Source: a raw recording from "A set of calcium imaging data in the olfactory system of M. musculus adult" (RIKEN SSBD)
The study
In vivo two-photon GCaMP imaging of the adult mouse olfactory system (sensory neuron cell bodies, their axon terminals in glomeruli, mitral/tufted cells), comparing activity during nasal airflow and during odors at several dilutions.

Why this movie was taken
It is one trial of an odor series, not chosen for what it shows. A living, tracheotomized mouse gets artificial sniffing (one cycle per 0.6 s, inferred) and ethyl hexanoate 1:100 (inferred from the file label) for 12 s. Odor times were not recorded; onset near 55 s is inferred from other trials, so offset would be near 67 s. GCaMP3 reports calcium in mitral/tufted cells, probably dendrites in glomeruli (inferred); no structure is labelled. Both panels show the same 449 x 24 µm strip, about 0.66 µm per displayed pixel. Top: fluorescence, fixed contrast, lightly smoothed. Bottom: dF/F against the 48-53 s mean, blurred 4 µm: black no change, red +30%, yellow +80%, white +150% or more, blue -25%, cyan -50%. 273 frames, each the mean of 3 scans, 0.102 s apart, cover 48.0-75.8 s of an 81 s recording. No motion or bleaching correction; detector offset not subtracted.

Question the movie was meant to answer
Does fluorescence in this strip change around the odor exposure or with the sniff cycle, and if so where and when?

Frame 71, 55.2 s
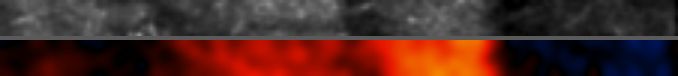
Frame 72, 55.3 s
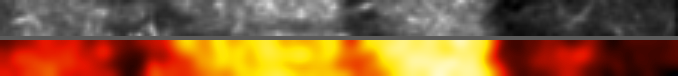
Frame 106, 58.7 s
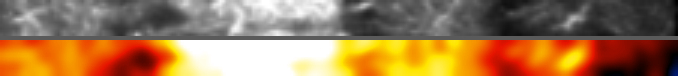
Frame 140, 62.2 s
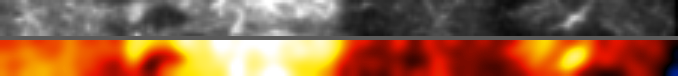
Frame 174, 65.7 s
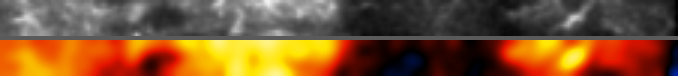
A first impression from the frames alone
The fastest-rising territory loses its response during odor, then regains sniff-locked activity seconds after inferred offset. Seen: this territory rises first and steepest (40-50% at 55.2 s, >150% by 55.9 s). It fades mostly after 57.3 s, is near its mean by about 64 s, stays there until about 70.4 s, then regains sniff-locked peaks up to 48%. Its neighbour stays well above its mean throughout. Earlier notes report the same sequence in three repeats. Known: strongly stimulated sensory neurons can stop spiking by depolarization block or adaptation. Inference: this could be a high-affinity glomerulus whose axons fall silent at 1:100 and fire again as residual odor falls into their working range. That would explain in one step the early onset, the collapse, the delay after offset and the sniff-locked return. Lateral or presynaptic inhibition followed by release is the main alternative.

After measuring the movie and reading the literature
Strongly driven smell unit quiets, then returns late
In four of four repeats, probably from one mouse, a patch of the smell center answered a strong fruity odor first, fell back to about its resting level while its neighbor stayed active, and began to answer each sniff strongly again about five seconds after the odor apparently stopped; why it does so is untested.

What is untested comes first. No odor trace, blank, weaker odor or sensory-terminal recording is available here, so neither the cause nor the site of this effect is shown. The evidence is one territory in four repeats, probably one mouse.

Within that limit the sequence is real in 4 of 4 trials. The territory right of the mid-strip edge leads its neighbor by 40-60 ms at half-peak (finer than one frame, by interpolation) and peaks near +2.0. It halves within 2.6-2.8 s and lies within 0.05 of its pre-odor mean from about 64 to 70.5 s in the main movie, while the neighbor stays near +0.9 to +1.1. The neighbor steps up 12.04 s after onset in 4 of 4, a likely offset marker. Measured from its own quiet level, the territory returns 5.0-5.3 s later in 4 of 4, in the footprint of its first response while the neighbor falls. Sniff-rate amplitude more than doubles over the quiet phase.

The territory is not silent in between. A 3-4% rhythm survives, displaced 133-154 degrees from the pre-odor rhythm, with perhaps 30 degrees of clock error. This goes against complete axonal silence.

Could the processing produce it? Averaging three scans and a 4 um blur cannot create a territory-wide change lasting seconds; they limit only the onset lead. Clipping hides the peak, which the gray panel recovers. The excerpt ends at 75.8 s, so the late return's true maximum and end are unseen. Shifts under 2 um partly follow the quiet phase and may bias values near zero, but cannot easily make one territory rise as others fall.

The preferred reading is an over-driven sensitive glomerulus returning as residual odor fades. Sensory adaptation or block would do this, but silencing of sensory neurons is chiefly described without OMP, and strong-odor adaptation of glomerular input is known. Bulbar inhibition fits about as well: the most sensitive output glomeruli are reported as the most non-monotonic, output can adapt more than input, and the neighbor has dropped to 0.52-0.65 at each return. My earlier counter-argument from trial 9 failed on rechecking and is withdrawn. OFF rebound is also known.

The nearest opened paper is PMC11908152. What remains as new is the collapse and delayed sniff-locked return within a trial, not found in the passages read. The source paper was not found and the closest peripheral-adaptation paper could not be opened, so this novelty is provisional.

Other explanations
1. Inter- or intraglomerular inhibition at high total drive, released as neighbors decline: 32% (counted inside the 60% above). For: PMC11908152 reports that more sensitive mitral/tufted glomeruli are more non-monotonic and models this with inhibition; B is at 0.52-0.65 at C's return, a fairly narrow range. Against: D, beside C, is spared. I withdraw my earlier argument that trial 9 returned early despite a high neighbor: against each trial's own quiet level that difference nearly vanishes.

2. Adaptation plus a circuit OFF response unrelated to residual odor: 23%. For: OFF activity and rebound in mitral/tufted glomeruli are reported (PMC13066794). Against: starts 5 s after the marker, gradual and sniff-locked.

3. Recovering airflow response or state drift: 12%. Against: late sniff amplitude is 2.2-2.3 times pre-odor and phase differs from pre-odor in 4 of 4. No blank, so not excluded.

4. Motion, focus, bleaching or display: 5%. For: apparent shift reaches 2.6 px and is largest in the quiet window in most region measurements, partly relaxing later, so it loosely follows C's quiet phase. Against: under 2 um, and C alone rises late while neighbors fall; sniff-rate image motion is at most 0.16 px.

5. Delivered odor running down during exposure: not favored; a sensitive territory should fade last, yet it fades first.

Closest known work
NEAREST OPENED: PMC11908152 (passages), awake 2-photon imaging of mitral/tufted glomeruli. Same: sensitive glomeruli give smaller output at high concentration. Differs: compares concentrations, states the drop is not rapid adaptation; no delayed return located. Left as new: the within-trial collapse, the 5 s delay after offset and the sniff-locked return.

PMC8059884 (opened): glutamate on mitral/tufted dendrites turns from sustained to strongly adapting at higher concentration in some glomeruli. Differs: 2-4 s odor; no late sniff-locked return located.

PMC7198493 (opened): depolarization-induced silencing of sensory neurons, chiefly without OMP; heterozygous neurons are protected.

PMC4585128 (opened): a 30 s odor reduces later responses through the periphery, recovering over minutes, slower than here.

PMC8474650 (opened): mitral/tufted output adapts more than nerve input.

PMC13066794 (opened, passages): OFF responses and rebound in mitral/tufted glomeruli.

PMC5517565 (opened): input-output concentration comparison; no collapse and return found.

Lecoq, Tiret and Charpak 2009 (PMC6666444): could not be opened; by title and citations probably the nearest precedent, so novelty is provisional.

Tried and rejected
Glare from B as the source of the late return: rejected, B falls while C rises in its own footprint.
Glare as the source of the residual rhythm: not favored; amplitude dips near x 350-380 and phase departs from B after offset.
Sniff-rate image motion as its source: not favored; at most 0.16 px, while the rhythm is 2-5 times the off-rate maximum in most windows. Brightness or out-of-plane motion at the sniff rate is not excluded: before odor all territories share a rhythm of similar phase and size.
Display clipping: peaks recovered from the gray panel.
Trial 9 as evidence against inhibition by B: withdrawn.
A late phase advance of about 28 degrees in C: not claimed, within sniff-clock error.
The irregular spot at x 125-142 was not pursued.

